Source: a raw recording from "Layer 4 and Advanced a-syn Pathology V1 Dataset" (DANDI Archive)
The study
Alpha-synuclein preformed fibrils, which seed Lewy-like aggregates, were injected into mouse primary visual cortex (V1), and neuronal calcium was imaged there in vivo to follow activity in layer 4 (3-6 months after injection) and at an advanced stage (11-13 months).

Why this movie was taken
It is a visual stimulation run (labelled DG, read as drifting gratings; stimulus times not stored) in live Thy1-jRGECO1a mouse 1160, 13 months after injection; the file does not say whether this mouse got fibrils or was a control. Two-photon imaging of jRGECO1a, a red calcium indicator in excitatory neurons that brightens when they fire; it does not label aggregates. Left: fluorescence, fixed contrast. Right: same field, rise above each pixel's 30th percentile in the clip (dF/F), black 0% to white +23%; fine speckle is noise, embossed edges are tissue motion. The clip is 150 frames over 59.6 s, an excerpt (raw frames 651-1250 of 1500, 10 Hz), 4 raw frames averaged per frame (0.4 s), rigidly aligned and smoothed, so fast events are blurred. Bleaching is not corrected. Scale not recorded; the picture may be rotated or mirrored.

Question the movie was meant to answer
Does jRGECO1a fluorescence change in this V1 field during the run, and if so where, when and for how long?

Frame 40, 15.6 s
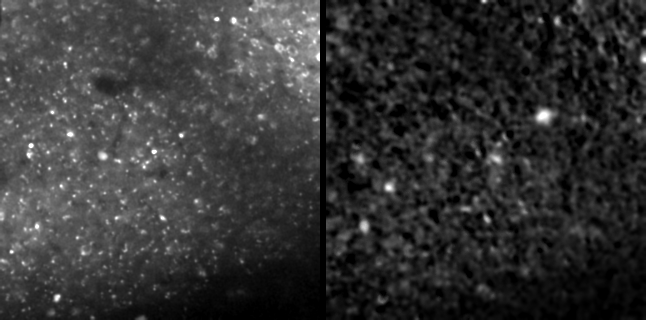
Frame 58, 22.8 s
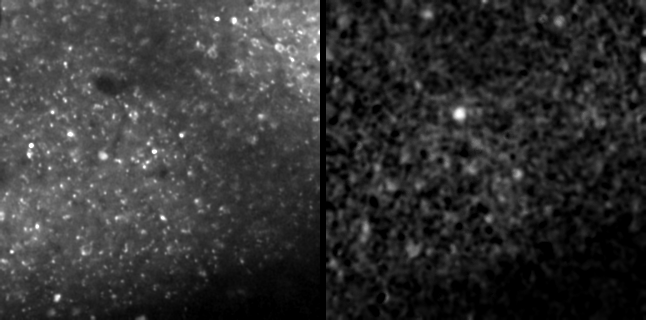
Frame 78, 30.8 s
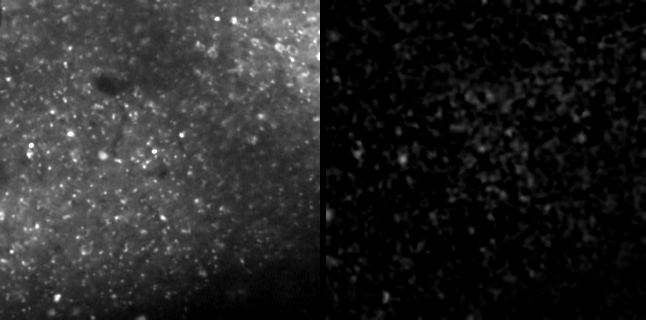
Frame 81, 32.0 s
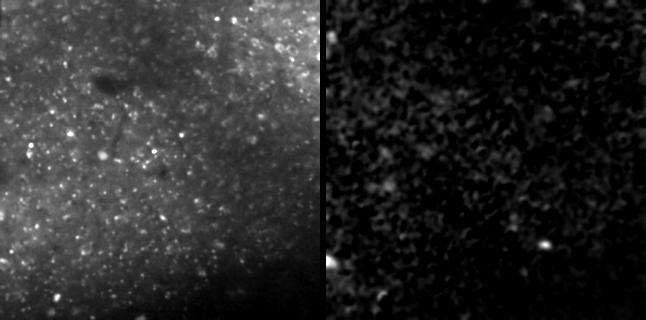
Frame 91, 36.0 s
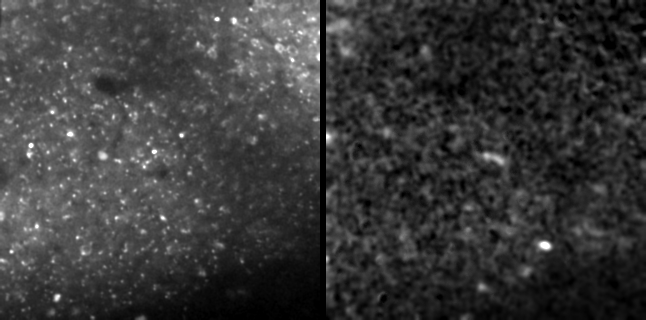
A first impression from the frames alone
One beaded process seems to signal in separate compartments: outer bead alone, whole trail, then inner site alone. Seen: a bead on the outer part of the trail is bright alone at 10.0 s, faint at 13.6 s and bright again at 34.0 s, at what looks like the same place. The whole trail is lit at 15.2 s. At 27.2 s the inner site saturates with only a short tail. My notes put the trail (14.8 s) before the inner flare (15.2 s). Inference: if this is one neurite, its segments can load calcium independently, as local dendritic events would, and once the activity seemed to run inward. A 0.4 s lag is far too slow for an action potential. Alternatives are separate axonal boutons or crossing neurites that only look continuous, or out-of-plane parts of the process.

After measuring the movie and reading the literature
Independent spots misread as one compartmented nerve branch
Two spots in mouse visual cortex flash at different times and once, briefly, a faint beaded line appears between them, and the timing fits two separately active cells better than one nerve fibre signalling in pieces, although no depth images exist to prove it.

The test that would settle this, a z-stack showing whether the trail is one fibre, cannot be run; nor can raw 10 Hz timing. What follows rests on one mouse, one clip and one trail event.

Seen: two spots flash. The outer has two large events and the inner three; 4 of these 5 belong to one site alone. In the fifth, at 14.8-15.2 s, a faint broken chain appears on a gentle curve between them, stronger than any of 800 displaced paths in the same frames, with local shifts of at most 0.2 px. The first reader described these frames fairly, except that the 13.6 s flash is near noise and the trail has unlit stretches.

Parts of one process should usually share events. Inner and outer correlate at 0.06; a constant 20% share of the inner signal would have raised this to 0.35. The outer spot is as large as a typical active spot in this field and about 3.5 times the area of static puncta, so I infer a small cell body rather than a bead. All five large events sit on field-wide brightenings, but different ones for the two sites, as differently tuned cells might; that cause is untested.

Several measurements go against a tidy account. The inner spot is stretched along the trail at frame 38. Shared drive does not clearly explain the joint event: only 3 of 20 other spots rose, about the usual number. The middle bead leads the inner site with r=0.44, but accompanies only 2 of 4 inner rises strongly and also rises without it; the link fades when events are left out. A passing process that fired once remains possible.

Inward travel is not shown. With smoothing undone, all three sites begin in the same 0.4 s frame. Averaging four raw frames and smoothing across time hides any faster order, the projection of one plane can make separate structures look joined, and the excerpt (600 of 1500 raw frames) limits events to five. The flashes are not produced by the display, since they appear in the left panel; the apparent sequence could be.

In V1 neurons with proven continuity (PMC6974354), about 3% of tuft events were branch-specific, mainly the smallest, and coincident peaks differed by up to 1 s. Here the lone outer events are its largest. Nothing new remains. The other movies give no usable test, the record gives no injection status, and its paper was not found.

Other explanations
Each shares the same single trail event. 1) One neurite with separately active segments, about 7%: curved alignment for; 4 of 5 events unshared, soma-sized outer spot and unlit gaps against. In V1 tufts 3% of events were branch-specific, mainly the smallest; here the lone outer events are its largest. 2) A third, passing process that fired once across both sites, about 15%: for, all parts rise in frame 38 and the trail falls before inner peaks; against, 1 occurrence. 3) MidA is a short process of the inner cell (compatible with the main reading): all-frame r=0.44 at one-frame lead, null 0.28, 99th percentile of field pixels. But midA exceeds z 3 in only 2 of 4 inner rises (39, 80), also reaches 3.3 at frame 18 with inner silent and 2.3 at 87 with outer; r falls to 0.28 and then 0.18 with one and two events left out. Unproven. 4) Motion or raster artefact, about 3% (11 against). 5) Chance noise or another unlisted cause, about 5%. Inward propagation: no onset lag is resolved.

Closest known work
Nearest: PMC6974354 (passages opened). Same: V1, somatic and dendritic calcium in single neurons. Differs: GCaMP6, z-stacks proving continuity; on average 3% of tuft events branch-specific, coincident peaks up to 1 s apart. Nothing is left as new beyond it. PMC6821494 (passages opened): motor cortex, soma plus contiguous dendrite; most dendritic events coincide with global ones, independent ones rare. PMC6664352 (passages opened): review; apparent branch-specific events may be global events that did not reach every branch. PMC6181368 (passages opened): Thy1-jRGECO1a half-decay 110-180 ms, and lysosomal accumulation. PMC8643497 (passages opened): fibril-seeded mouse, layer 2/3 somatosensory cells; different area; no compartment analysis in the passages read.

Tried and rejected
Motion or raster lines (rejected). Pure noise for the trail (rejected for frames 38-39; the path statistic is also high at 25 and 86-87 because of the outer spot alone). Onset order (same frame for all three). Shared network drive at frame 38 (not supported by other spots; frame 39 ranks only 29th of 150 for bright pixels). MidA leading the inner site (rests on few events). Elongated-event survey (insensitive). Same-site test in rec_16238471 (weak registration). Not possible: z-stack, raw 10 Hz frames, all 1500 frames, stimulus times.

